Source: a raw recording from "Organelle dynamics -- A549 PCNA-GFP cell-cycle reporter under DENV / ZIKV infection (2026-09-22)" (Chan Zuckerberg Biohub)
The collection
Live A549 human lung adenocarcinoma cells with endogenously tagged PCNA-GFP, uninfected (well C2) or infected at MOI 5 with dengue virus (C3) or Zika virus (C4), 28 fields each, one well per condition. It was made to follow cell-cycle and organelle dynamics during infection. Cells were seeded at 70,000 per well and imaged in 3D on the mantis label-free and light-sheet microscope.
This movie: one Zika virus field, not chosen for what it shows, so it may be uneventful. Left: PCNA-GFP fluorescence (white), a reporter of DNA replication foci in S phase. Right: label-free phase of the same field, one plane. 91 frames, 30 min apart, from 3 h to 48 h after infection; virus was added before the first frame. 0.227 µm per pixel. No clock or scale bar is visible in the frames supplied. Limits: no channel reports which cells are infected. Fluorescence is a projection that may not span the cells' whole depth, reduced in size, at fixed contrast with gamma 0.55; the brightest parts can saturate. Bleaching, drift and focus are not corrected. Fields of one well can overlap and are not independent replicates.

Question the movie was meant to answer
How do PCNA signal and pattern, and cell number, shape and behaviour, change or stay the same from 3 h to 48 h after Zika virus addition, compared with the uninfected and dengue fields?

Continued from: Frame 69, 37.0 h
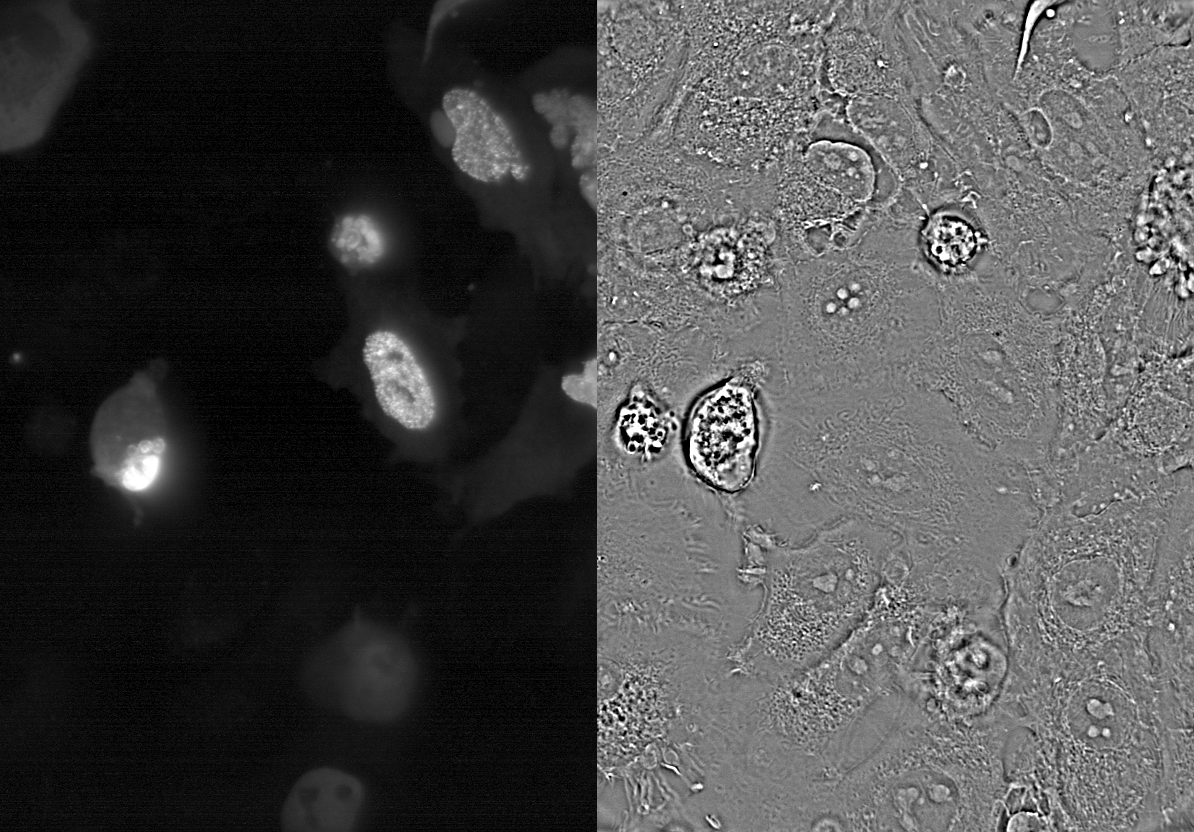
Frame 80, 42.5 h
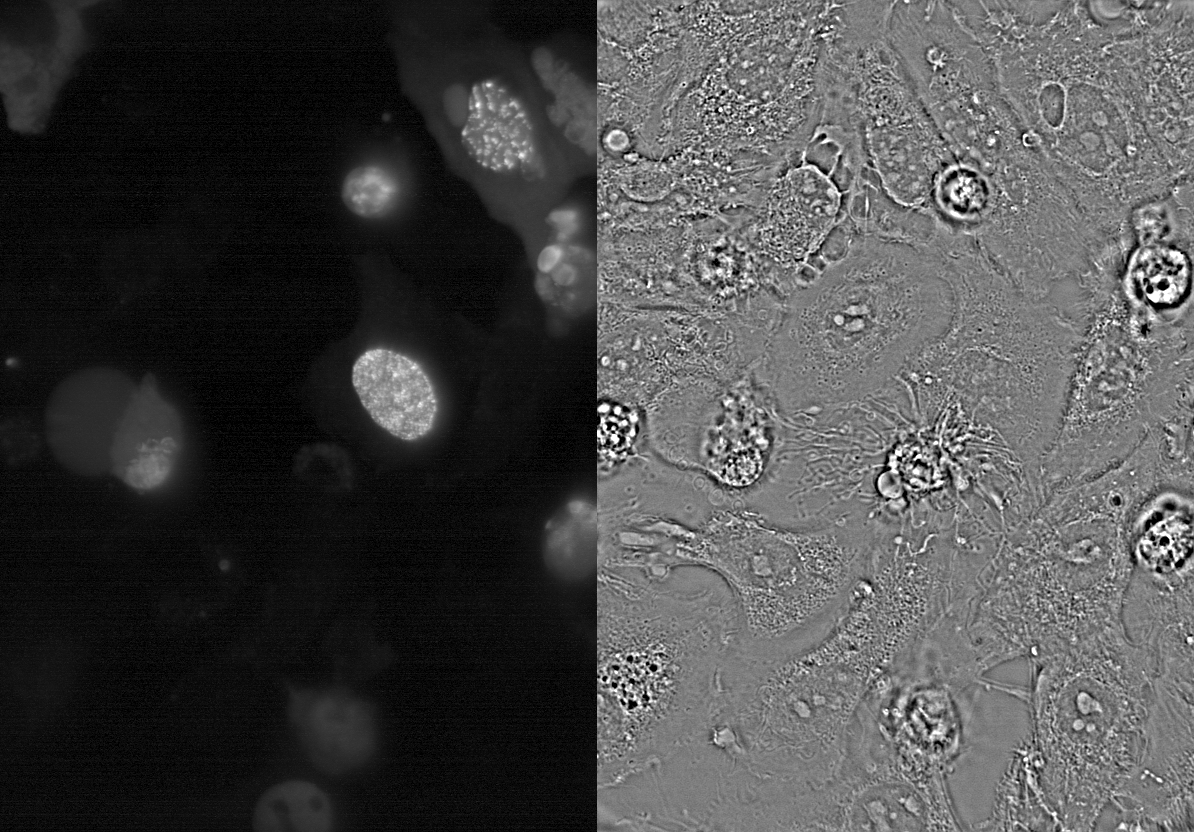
Death spreads here while two nuclei keep replicating. The central flat cell, with PCNA barely detectable, keeps its nucleoli until 40.5 h. By 41.5 h it has collapsed onto radiating retraction fibres, and it is blebbing but undivided at 42.5 h. Death is likelier than mitosis, though a similarly retracted cell did divide at 28.5 h.

The left-centre dying cell swells a smooth blister from about 39 h. PCNA fills this blister but granular organelles do not, so its membrane probably lifted off the cortex as water entered. It dims steadily from 39.5 h, suggesting slow leakage or dilution in secondary necrosis. Two labelled cells die at the right edge. The one blebbing at 37.0 h scatters its PCNA into separate bodies by about 38.5 h and contracts, as in apoptosis. A second, spread cell retracts around 37.5 h, and a compact bright body, probably its remains, lies at the edge by 42.0 h.

The lobed upper-right nucleus goes from fine texture to fewer, brighter foci on darker nucleoplasm by 42.5 h, suggesting late S after roughly 17 h, whereas its sister lost its foci by about 38 h, after roughly 13 h. The lower central nucleus rounds and enlarges with fine, even foci, still in S about 9.5 h after entry. Replication persists, but infection status remains unknown.

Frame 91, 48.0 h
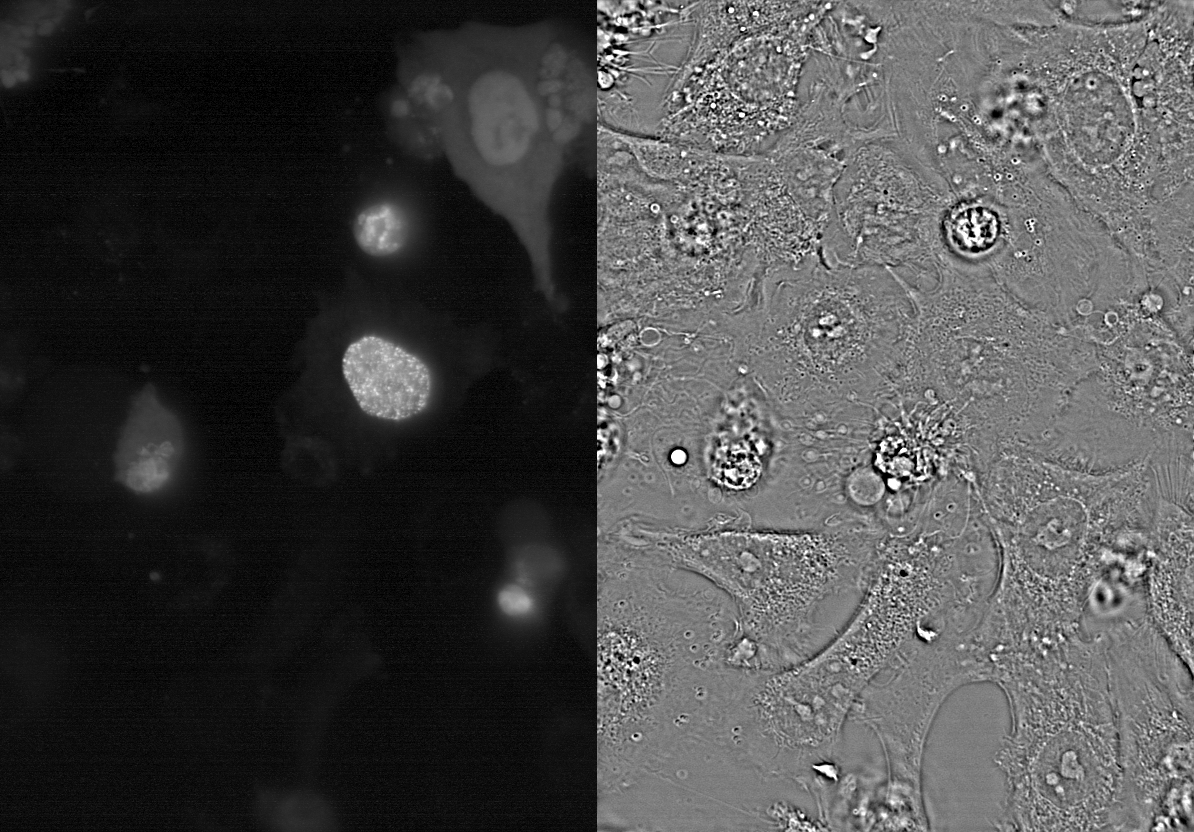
The surviving labelled cells still progress through the cycle while deaths continue. In the lobed upper-right nucleus, PCNA gathers into a few large foci at 43.5 h and is smooth around dark nucleoli by 44.0 h, so late replication finishes after about 18–19 h in S. Between 44.5 and 45.5 h its nuclear PCNA falls by about a third and the micronucleus-like body fades to the cytoplasmic level, as if that body's envelope had failed. The cell stays undivided at 48 h, probably in G2. The lower central nucleus keeps dense, fine foci about 15 h after S entry without a clear late pattern. S phases this long are not peculiar to the infected well, since six completed in uninfected fields took about 12–20 h.

The left-centre dying cell's PCNA-filled blister keeps fading gradually and is nearly gone by 48 h while its condensed body remains, consistent with slow leakage rather than sudden rupture. The cell on retraction fibres never divides and still blebs, supporting death over mitosis. The second labelled right-edge corpse compacts its PCNA into a bright clump, and the top-left labelled cell retracts by 48 h with its PCNA broken up, so it is probably dying.

Many flat cells persist among the corpses, whereas uninfected fields are nearly confluent by now. Deaths could reflect Zika, but infection is unmarked.

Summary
PCNA-GFP reports replication in these A549 cells: clamps gather into foci during S phase and are smooth outside it. Up to about 24 h, labelled cells cycled without a visible block. The large lobed nucleus moved from rim foci (11 h) through large late foci (13 h) and a G2 of about 2.5 h to metaphase (17 h), and its daughters had rebuilt nuclei by 21 h. Both daughters then died, at 30.5 and 32 h. Other cells kept entering S phase, including one at 22 h and another at 33 h. A division at 19.5 h left one daughter nucleus lobed, and the last clear division was at 28.5 h.

Deaths began at 24.5 h and spread to cells inside and outside S phase. Some cells blebbed, fragmented their PCNA and contracted, as in apoptosis; others dimmed, suggesting leaking membranes. Survivors kept replicating: one nucleus finished S by 44.0 h after 18–19 h, and another still had fine foci at 48 h. Many flat cells persisted beside the corpses.

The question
The movie answers this partly. It shows an early phase of normal PCNA patterns and prompt divisions (3–24 h), then labelled-cell loss, blebbing and few divisions (26.5–48 h), while S-phase entry and foci persisted (33 and 48 h). The contrast between 21 and 48 h shows it best. Three uninfected fields, with the same PCNA patterns, became nearly confluent, still showed mitotic or newly divided cells after 31 h and held only occasional corpses. One dengue field and a second Zika field also accumulated corpses from about 27–31 h. Death and lost confluency therefore differ from the controls, whereas S-phase patterns and lengths do not clearly differ. Cells were not counted, and each condition is one well, so the difference is suggestive. Infection is unmarked, so no single death can be assigned to Zika.

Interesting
1. The upper daughter of the lobed cell carried a rounded, PCNA-poor zone beside its nucleus from 18.5 h, an hour after its division. The nucleus bent into a crescent around it by 28 h, and the cell was injured by 32 h. The zone could be a Zika-remodelled ER compartment (Zika builds one beside the nucleus in other human cells, PMC13517270) or organelles regrouped after mitosis. Confidence is moderate that something pressed on the nucleus, low that it was viral, since a cell in one uninfected field also had a C-shaped nucleus and later died. Test by fixing from 19 h and staining for dsRNA, NS proteins, ER and centrosome, or by correlative electron microscopy.

2. S phase was long with or without virus: about 11–19 h for completed cases here and 12–20 h in six uninfected nuclei, against about 7 h in HeLa cells (PMC3447815). The cell line, tag or imaging is therefore a likelier cause than Zika. Sister nuclei from the faulty division differed, at 18–19 h for the lobed one and about 13 h for the other. Confidence is high that S was long, low on cause. Test with EdU pulses, γH2AX or pRPA staining, and S-phase durations in all three wells.

3. Dying cells retained or lost PCNA differently, suggesting apoptosis in some and lytic death in others. One cell lost about a third of its PCNA within 30 min; another's blister faded over 9 h. Confidence is moderate, because focus also dims cells. Test with caspase and membrane-integrity dyes, caspase or necroptosis inhibitors, and an infection reporter.

